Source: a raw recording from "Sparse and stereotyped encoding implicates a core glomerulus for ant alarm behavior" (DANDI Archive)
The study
The authors image odour-evoked calcium signals in the antennal lobe, the brain's first smell centre, of living clonal raider ants (Ooceraea biroi). They ask how alarm pheromones are represented across its glomeruli, and how alike this is between individuals.

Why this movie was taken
It is one of many recordings in which different ants receive an alarm pheromone, a general odorant or paraffin oil (negative control); it was not chosen for what it shows. Here a worker 97-104 days into adulthood (ObirOrco-QF2, 15xQUAS-GCaMP6s, ie1-DsRed) receives 48% 6-methyl-5-hepten-2-one from 2.3 to 7.3 s. GCaMP6s in olfactory sensory neuron axons brightens as calcium rises. Right antennal lobe; by the record, up is lateral and right anterior, but the picture may be rotated or mirrored. Left panel: fluorescence, dim planes brightened. Right panel: rise over the first two volumes, black (0% or less) to white (+150%); falls are not shown. Two-photon maximum projection of 8 of 33 planes, 15 µm apart, 35-140 µm deep, so depth is lost and glomeruli may overlap. 40 volumes, about 1.2 s apart, 0-47.18 s; 0.385 µm per pixel. Sideways movement was corrected, bleaching was not; movement or depth drift can cause speckle, patches or bright edges at right.

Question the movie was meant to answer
Does fluorescence in the antennal lobe change around the odour pulse, and if so where, when and for how long?

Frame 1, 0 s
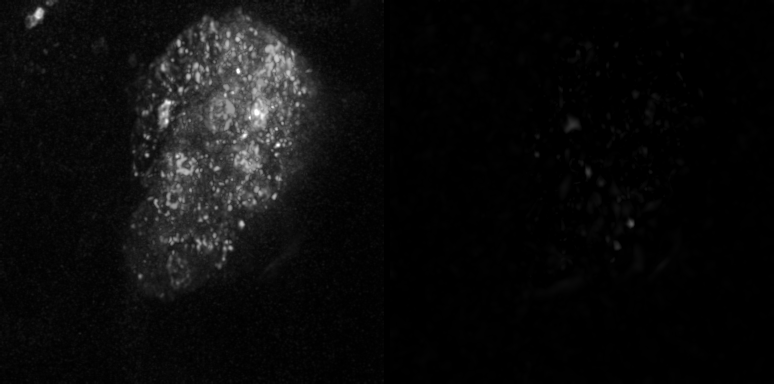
The filmed tissue is a worker's right antennal lobe, where olfactory sensory neurons from the antenna deliver their first report to the brain. In insects generally, each neuron usually expresses one main odorant receptor with the co-receptor Orco, and neurons sharing a receptor send their axons to the same glomerulus. There they synapse onto projection neurons and local interneurons. Clonal raider ants have about 500 glomeruli, so an odour's identity can be carried by which ones are active. GCaMP6s here sits in the sensory axons: when spikes arrive, calcium enters the terminals and the reporter brightens, so this movie reads the lobe's input, not its output. The test is whether 6-methyl-5-hepten-2-one, a volatile ketone used in alarm by various ants, recruits few or many glomeruli.

The odour has not arrived, and the axons are at their resting calcium level. Resting fluorescence outlines the lobe, with rounded, partly ring-like territories that are probably glomeruli. The dense bright puncta may be axonal swellings or autofluorescent granules; resting brightness alone does not show activity. The change map holds only faint scattered specks, with no glomerulus-wide rise, but this volume is itself part of the baseline, so it cannot rule out steady spontaneous firing.

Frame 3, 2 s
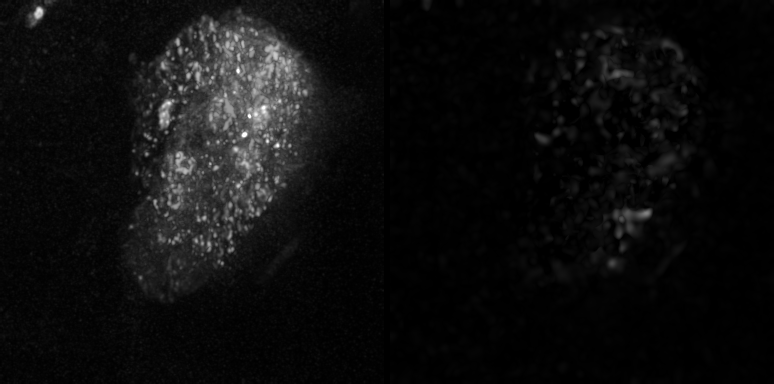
The sensory axons show no clear odour response yet. The pulse opens at about the time this volume is scanned. Molecules must still reach the antenna, enter the sensilla and open receptor-Orco channels, and spikes must then travel to the axon terminals before GCaMP6s can rise.

The change map is busier, with weak flecks and arcs across the lobe and one stronger patch near its edge, toward the narrow end. That patch was already faintly present a second earlier, before the odour, so the pulse cannot have started it. The brain has probably shifted slightly, perhaps in depth: puncta look stretched, the ring-like territory at the narrow end has blurred, and a faint strand outside the lobe also registers as a rise. Muscle contraction or haemolymph pumping in the living ant could cause this. Spontaneous firing in the patch's axons remains possible, but a sustained, glomerulus-shaped rise would be more convincing.

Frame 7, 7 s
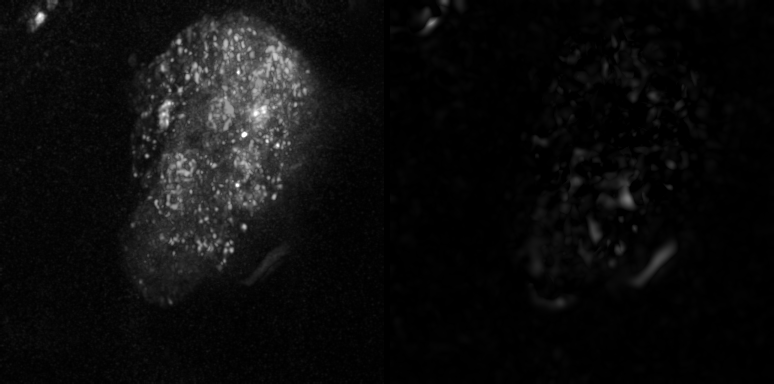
Nearly all of the odour pulse has passed, yet the sensory axons show no convincing recruitment of glomeruli. That early silence says little about whether they will respond. In closely related recordings from clonal raider ants, responses were typically not yet detected in the first five volumes, and the peak was measured over volumes 9 to 14 [PMC11265976]; at this movie's pace that would be about 10-16 s. A sparse response could also lie between the sampled planes.

The patch near the narrow end disappears at 4-5 s, returns at 6 s and is gone again at 7 s. That on-off pattern, with a dark, bright-rimmed hole appearing elsewhere at 6 s, favours brain movement over sustained calcium entry. The strand outside the lobe and a small wedge inside it strengthen and weaken together, while puncta thin out along the lobe's margin, probably as tissue moves through the imaging planes.

One small spot toward the narrow end strengthens from 6 to 7 s. It could be a late, local axonal response, but only persistence would separate it from movement.

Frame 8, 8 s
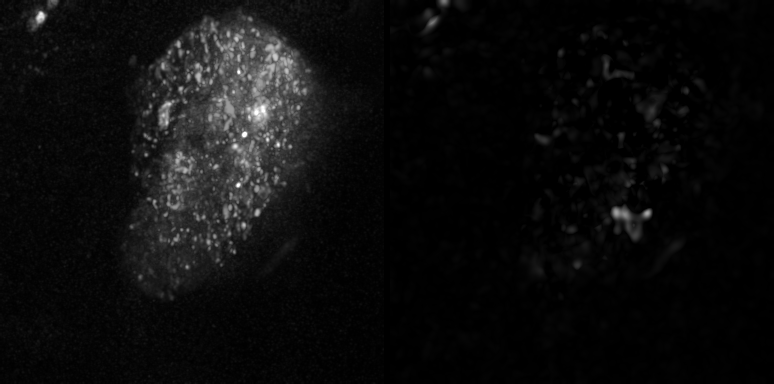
The sensory axons may be showing their first sign of recruitment just after the odour valve closes. One territory in the wide half carries a faint haze of about 10%, and the bright resting cluster beneath it looks fuller than during the pulse. Odour-driven calcium could begin this way, since responses in this preparation need not appear within the pulse. Similar faint rises lie in other places, however, so this volume alone is not convincing, and the lobe as a whole has not brightened.

The small spot from 7 s fails the persistence test: it is gone from its own place, and a brighter, branched cluster sits just beside it, further toward the narrow end. A glomerulus filling with calcium should brighten in place as a rounded territory, because its axon terminals are fixed there. This patch is angular, with two compact spots, and the fluorescence shows only dim tissue and scattered puncta there, so small shifts can produce large fractional rises. It also resembles the patch seen at 6 s, when the brain had moved.

The wedge has faded and the outside strand has dimmed, while puncta have rearranged across the lobe, so the brain has probably moved in depth again.

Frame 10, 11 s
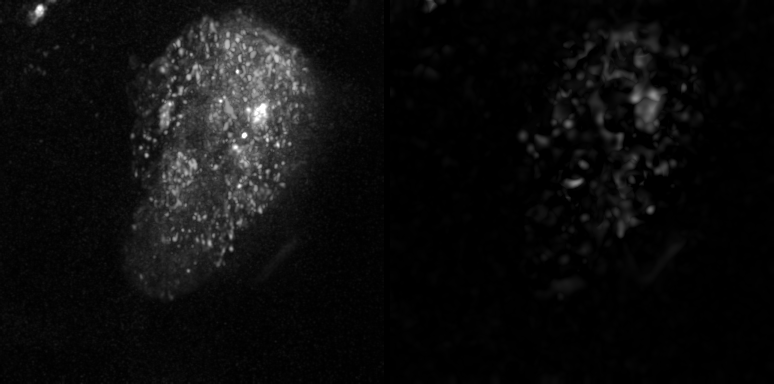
One territory in the wide half of the lobe now brightens in place, and calcium entry into one glomerulus's sensory axons is the likeliest cause. It was a weak haze of about 10% at 8 and 10 s. At 11 s it rises by nearly 40%, more than any other glomerulus-sized part of the lobe, as a compact, lobed patch over tissue that was already bright at rest. The rise comes almost 4 s after the valve closed, but that is within the usual response window of this preparation [PMC11265976]. In another recording of this ant with the same ketone, the same place also brightens and stays bright. Alarm pheromones tested in this species recruit only a few of the roughly 500 glomeruli [PMC11265976], so a single territory would not be surprising.

Movement still contributes to what the axons appear to do. The weak rises lie mainly in the narrow half at 10 s and mainly in the wide half at 11 s, while puncta rearrange and thin toward the narrow end, probably because tissue tilts or shifts in depth. The branched cluster from 8 s breaks into weaker spots and loses its shape, so it fails the persistence test. The new patch must hold its place as the puncta settle.

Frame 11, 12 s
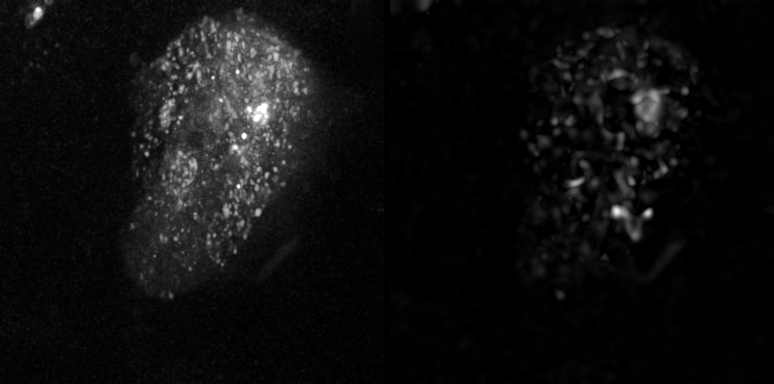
The territory in the wide half of the lobe strengthens further, as calcium building up in one glomerulus's sensory axons would. It keeps its place and lobed outline while its rise grows from nearly 40% at 11 s to just over 50%, and many puncta around it rearrange. Persistence alone is not decisive, because a curved strand and a short streak elsewhere in the lobe also stay in place. Neither is shaped like a glomerulus, so part of the brain is probably resting at a slightly different depth from baseline, and that shift may enlarge the territory's apparent rise.

A forked cluster with two compact spots appears toward the narrow end, much like the one seen at 6 and 8 s. It was absent a second earlier, and puncta shift around it, so tissue moving back through the same planes is likelier than renewed firing, though a brief burst in a few axons remains possible. The lobe still shows no broad recruitment.

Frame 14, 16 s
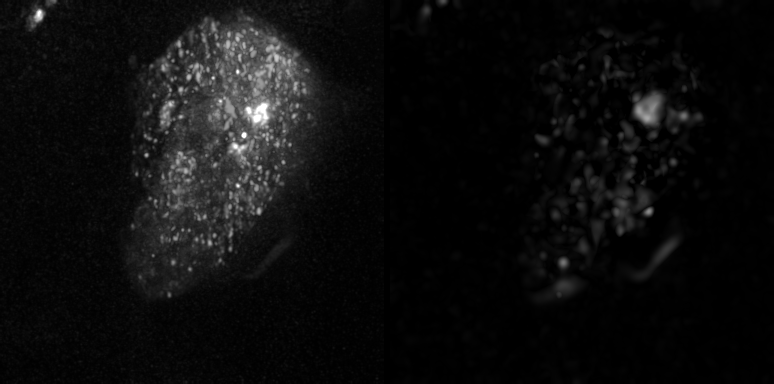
Calcium entry into one glomerulus's sensory axons is better supported, because the territory outlasts most of the movement around it. Its rise reaches about 65% at 13 s and is still near 60% at 16 s, as a solid, rounded patch over the bright resting cluster. Meanwhile the curved strand and short streak that once persisted alongside it fade by 16 s, as do most flecks in the wide half. Movement alone would not readily spare this one territory.

The brain has not returned to its baseline position, however: the strand outside the lobe strengthens at 13 s and stays raised, and an edge-like band shows at the narrow tip at 13 and 16 s. A second, fainter bright cluster beside the first at 13 and 16 s also marks displaced tissue, so part of the rise may still come from depth. The forked cluster loses its shape, leaving one compact spot.

The build-up over several seconds fits the slow course seen in a nearly still recording from another ant given this ketone, where one glomerulus also brightened from about 8 s and kept rising. Restriction to one territory suggests sparse recruitment.

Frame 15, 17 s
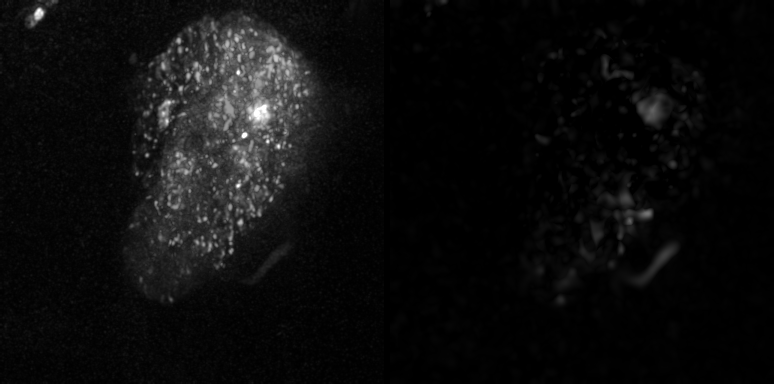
Calcium in one glomerulus's sensory axons probably remains raised while the brain comes closer to its earlier position. The territory loses about half of its rise within about one second but keeps its place and rounded outline. The rest of the lobe has quietened to the level of the pulse and just after it, yet the territory still stands nearly 30% above baseline, where it showed only a few per cent during the pulse. That contrast is hard to get from position alone.

The sudden drop itself is more likely movement than firing that stopped. The bright resting cluster under the patch loses its lobes and looks smaller, bright puncta nearby disappear, and the wide half looks smoother, as if the tissue had shifted in depth. Displacement therefore probably magnified the rise at 12-16 s without creating all of it.

Toward the narrow end, the compact spots give way to a straight-edged, cross-like figure, unlike any glomerulus and probably motion, while the strand outside the lobe stays raised. No broad recruitment appears.

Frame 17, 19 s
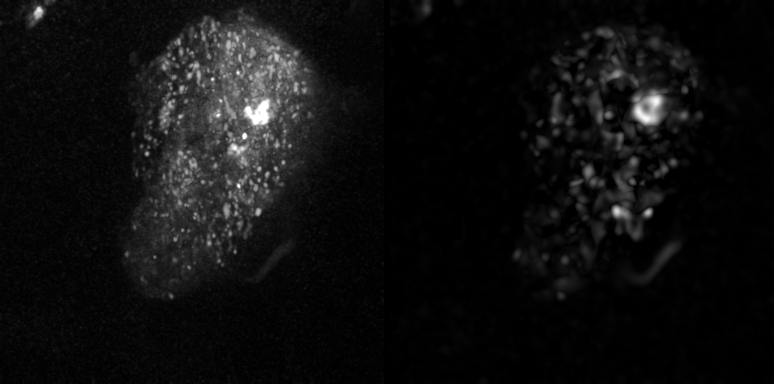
The sensory axons of the bright territory probably hold more calcium than a few seconds ago, although movement sets the moment of this flare. The territory stays raised at 17-18 s, then jumps within about a second to its strongest level so far, about 100% above baseline, nearly 12 s after the valve closed. The resting cluster regains its bright lobes, flecks rise across the lobe, and the forked cluster with two spots reappears toward the narrow end, as at 8 and 12 s. The brain has therefore probably swung back to a depth it held before.

That return gives a useful comparison. The rest of the lobe looks much as it did at 12-13 s, but the territory was then only 50-65% above baseline. Position cannot easily explain that growth, so slow calcium build-up in one glomerulus is likely, with an imperfect match in depth as the main alternative.

The rise is now a ring with a darker centre. In honeybees, sensory axons end in the outer cortex of the glomerulus [PMC3807565], but the centre may also look dark because the cluster is brightest there at rest, which makes the same added light a smaller fractional rise.

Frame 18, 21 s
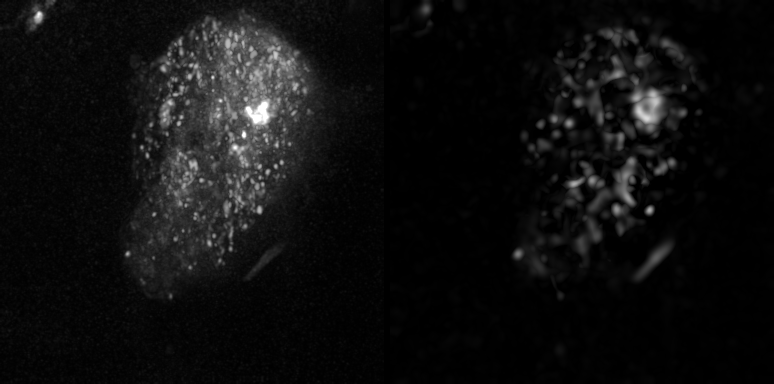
The territory loses some of its rise but stays in place, still a ring around the same darker centre. A slow fall in axonal calcium could look like this, but one modest step is no larger than its earlier swings. The ring itself is informative: a sideways slip of the bright resting cluster should leave a one-sided crescent, whereas a nearly closed ring points to real brightening or a change in depth.

Depth change probably shapes the size of each step, because the brain keeps moving. The strand outside the lobe straightens and strengthens, more flecks rise through the middle of the lobe, and the forked cluster breaks into separate spots and a branched figure. None of these forms a second rounded territory, so the sensory input still shows no broad glomerular recruitment.

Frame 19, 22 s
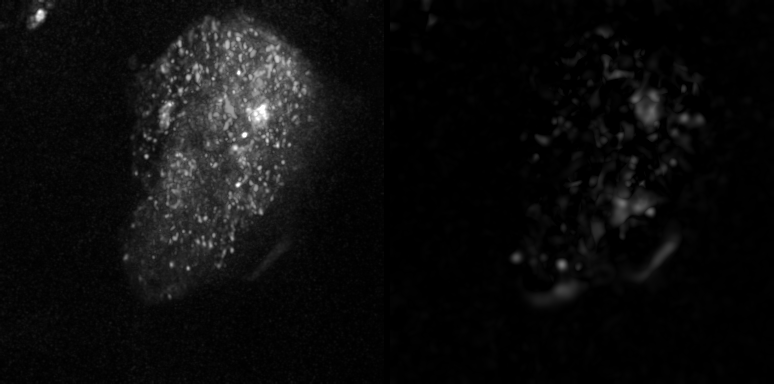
The brain has probably shifted in depth again, and the territory's signal drops with it to a smaller rise that movement does not remove. The territory goes from about 80% to about 30% above baseline in roughly one second, and its ring breaks into a dim, patchy area with two small spots at one edge. Axons that stopped firing could lose some GCaMP6s signal quickly, but the bright resting cluster beneath also shrinks and loses its lobes, and flecks fade across the lobe, so position is the likelier cause of the step.

Something similar happened at 17 s, with a dimmer territory, a smaller cluster and a cross-like figure toward the narrow end, which returns here. An edge-like band at the narrow tip also marks displacement. Yet in both quieter volumes the territory settles near 30%, well above its level during the pulse. That repeated remainder is best explained by calcium still raised in one glomerulus's sensory axons; no broad recruitment appears.

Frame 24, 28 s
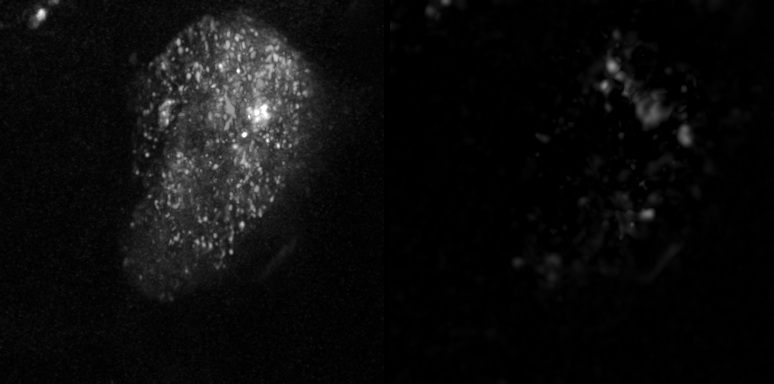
Calcium in one glomerulus's sensory axons most likely stays raised, because the territory keeps its rise while several signs of movement subside. It stays weak and patchy through 24 s, refills into a rounded, partly ring-like patch at 25 s, and is still about 30% above baseline at 28 s. Over the same stretch the strand outside the lobe and the band at the narrow tip fade, and most flecks disappear. The refilling itself accompanies a fuller, lobed resting cluster, so depth may have helped it.

A pair of compact spots toward the wide end strengthens at 24 s and holds its place to 28 s. By then faint signal links it to the territory, and a new spot appears near the lobe's margin. Neighbouring axons could be active, but this oblique row could also mark tilted tissue, and the bright object outside the lobe still shows edge-like rises. Near the narrow tip, a faint ring over dim tissue appears at 24 and 27 s; it could be another glomerulus or tissue brought into the planes.

About 20 s after the valve closed, a still-raised territory means a long-lasting signal. Broad recruitment remains absent.

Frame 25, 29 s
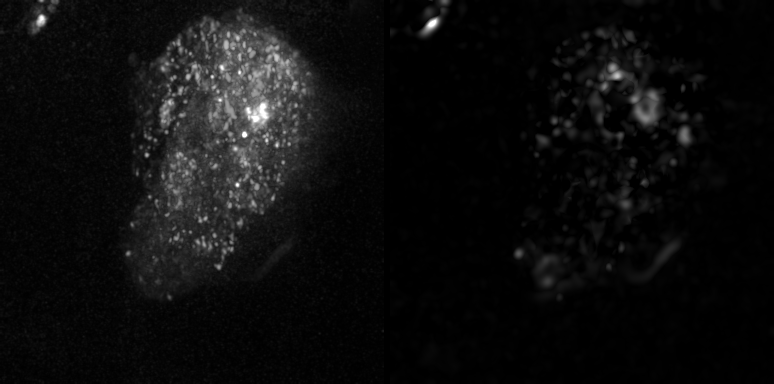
The brain has probably moved again, and the bright territory regains its ring as it does so. In about one second the patch becomes a rounder, somewhat brighter, nearly closed ring with a dark centre, much as at 19-21 s, over a resting cluster whose lobes look more separate. Renewed calcium entry into one glomerulus's sensory axons would brighten it, but flecks also rise across the lobe, the strand and the bright object outside it strengthen sharply, and the faint ring at the narrow tip returns. Sensory input to one glomerulus would not explain those changes together.

The faint link to the compact spots breaks up and those spots rearrange, so the oblique row was more likely tilted tissue than neighbouring active axons. The compact spot toward the narrow end is lost, while the one near the margin holds its place.

The territory was also raised when the flecks were few, so a lasting calcium rise probably lies beneath the depth-dependent swings. No broad recruitment appears.

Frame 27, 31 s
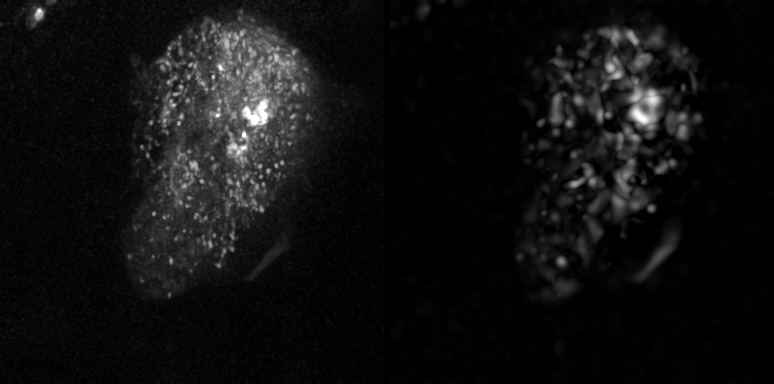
The brain most likely makes its clearest depth shift so far, so the lobe-wide rise should not be read as broad odour input. At 31 s patches rise through both halves of the lobe, but they form an irregular mosaic about the size of puncta rather than rounded glomeruli. A second bright cluster beside the resting one, seen more weakly at 13-21 s, is now at its fullest, while the strand outside the lobe sharpens and lengthens. Calcium entering sensory axons would not reshape a strand outside the lobe.

The order is more interesting for the bright territory. Its ring brightens strongly at 30 s, while most of the lobe is still dark, and stays bright at 31 s. That leaves room for added calcium in one glomerulus's axons, but the second cluster also strengthens at 30 s, so the shift had probably begun. A new burst over 22 s after valve closure is not needed: axons already raised for some 20 s, brought more fully into the planes, would look the same.

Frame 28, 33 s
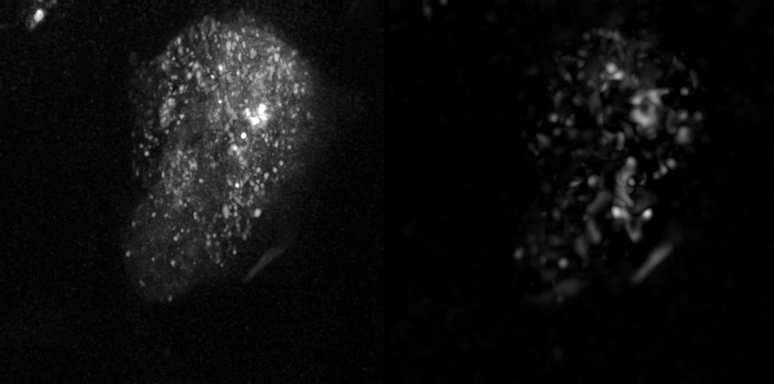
The brain most likely moves back in depth within about a second, and the lobe-wide mosaic subsides with it. The second bright cluster, fullest at 31 s, gives way to a few separate puncta, while the strand outside the lobe stays as raised as before. Objects entering and leaving the planes this quickly support reading the 31 s rise as displaced tissue rather than broad sensory input.

The bright territory dims in the same step yet keeps its ring, now with a straight streak along one edge that no glomerulus would be expected to produce. Falling axonal calcium could dim it, but the shared timing favours depth change for the step itself.

Toward the narrow end, the forked cluster with two compact spots returns, as at 8, 12 and 19 s. The lobe around the territory resembles 12 and 19 s most, yet the territory's rise differs between these visits: about 50% at 12 s, nearly 100% at 19 s and about 50% now. That pattern suggests calcium that built up slowly and has since partly fallen, though an imperfect match in position could also contribute.

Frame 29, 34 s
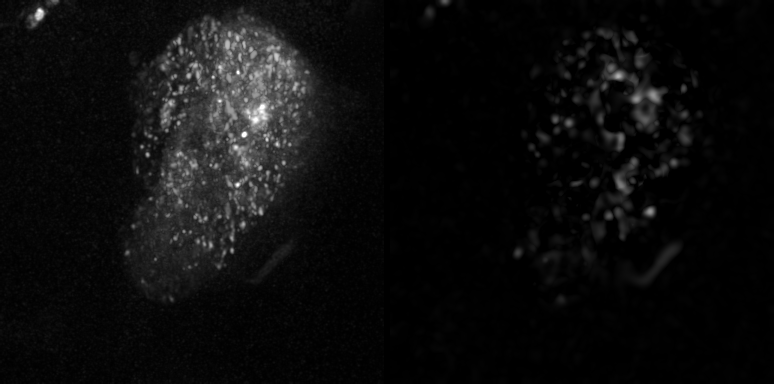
The bright territory dims for a second step, as a slow fall of calcium in one glomerulus's sensory axons would predict, but the brain is probably still changing depth. The territory holds its place as a fainter ring, and most of its remaining rise now sits in two spots on one edge. Terminals clearing calcium together should fade more evenly. The resting cluster beneath also looks smaller and less lobed, as it did when the territory dimmed at 17 and 22 s, so this pairing has now occurred three times.

Toward the narrow end, the forked cluster breaks up, leaving one strong compact spot and several weaker ones. The strand outside the lobe dims but appears longer and bent, which points to displacement rather than simple settling. An angular patch in mid-lobe persists, though its shape is unlike a glomerulus. The territory still stands nearly 30% above baseline, so its axons probably keep some raised calcium; no broad sensory recruitment appears.

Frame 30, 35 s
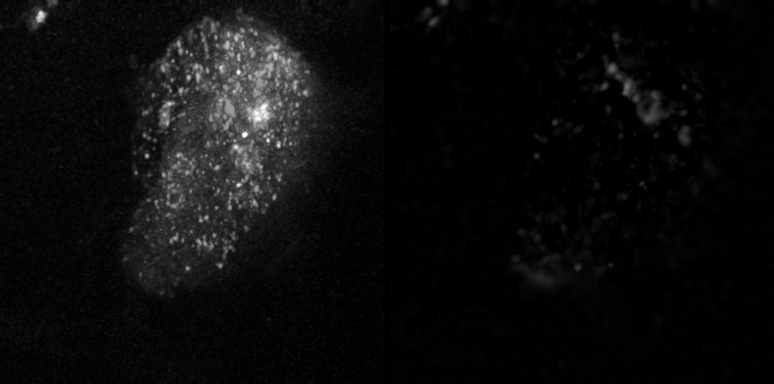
The lobe falls nearly silent, and the bright territory is left as one of its few clear rises. Within about a second most flecks, the mid-lobe patch and the strand outside the lobe disappear, probably because the brain has moved back nearer its baseline depth. The territory keeps its place as a broader, more even ring without the two strong edge spots, about 20% above baseline.

The oblique row of compact spots running from the territory toward the wide end also returns, and the spot near the margin holds its place. A row that comes back with the same surroundings suggests fixed tissue seen at a recurring depth, though activity in neighbouring axons is not excluded.

Comparing only quiet volumes reduces the effect of movement: the territory stood near 30% at 17 and 28 s and is lower now, well above the few per cent of the pulse. That fits calcium in one glomerulus's sensory axons declining slowly. But a band at the narrow tip and edges on the bright object outside the lobe show the tissue is still displaced from baseline. No broad recruitment appears.

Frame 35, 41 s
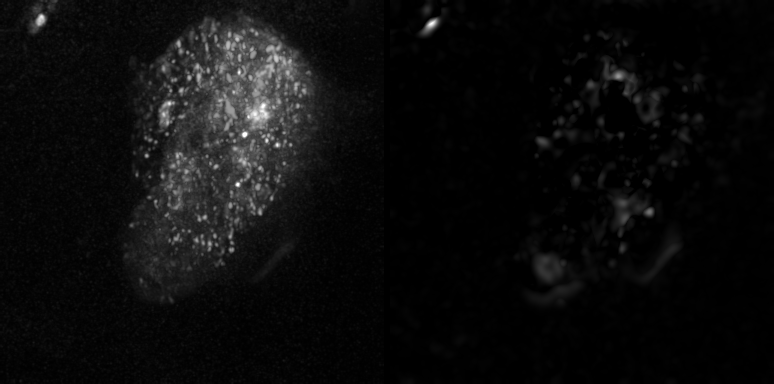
The brain has probably moved again, and a second rounded territory complicates the reading. It lies near the narrow tip, where a faint ring already showed at 24, 27 and 29 s: it returns at 36 s, is indistinct at 38 s, then becomes fuller over 40-41 s, with a darker centre. Calcium in another glomerulus's sensory axons could look like this, but its resting fluorescence is no brighter now than at the start. The tissue there is dim, so small shifts produce large fractional rises, and a displacement band lies right beside it, so movement is likelier.

The first territory keeps fading, to little more than 10% by 41 s, as slowly clearing calcium would. The two do not rise together as shared odour input might. Flecks, the outside strand and a dark, bright-rimmed gap all appear by 36 s, while the narrow-half cluster switches between branched and forked forms, forked at 40 s and branched again at 41 s. Such alternation suits tissue rocking through depth better than firing. The object outside the lobe flares at 41 s, again marking movement. No broad recruitment appears.

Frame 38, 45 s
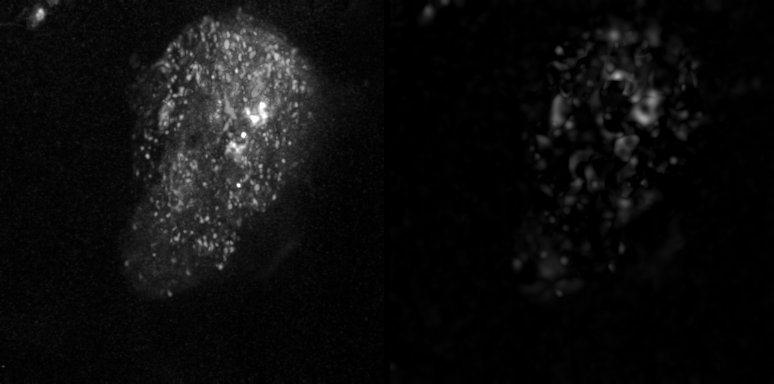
The brain has most likely swung again in depth, so the lobe-wide rise at 45 s is poor evidence of broad odour input. Within about a second the second bright cluster reappears beside the resting one and a mosaic of patches spreads through both halves. The first territory, only a faint ring from 41 to 44 s, flares in the same step to about 40%. Strong rings have repeatedly coincided with that second cluster, at 13, 19, 30-31 s and now, so depth probably magnifies whatever calcium remains in its sensory axons. This is not simply the 31 s position again: the strand outside the lobe dims, and the surrounding structures match only loosely.

The territory near the narrow tip dims at 42 s, is back at its 41 s strength at 44 s and is patchy by 45 s, more like tissue passing through the planes than steady input. The forked cluster, back at 42 s, also breaks up. An elongated patch at the lobe margin rises over resting tissue, but it did the same at 13, 19 and 30-31 s, each time with the second cluster in view, so it probably marks displacement rather than a burst of firing.

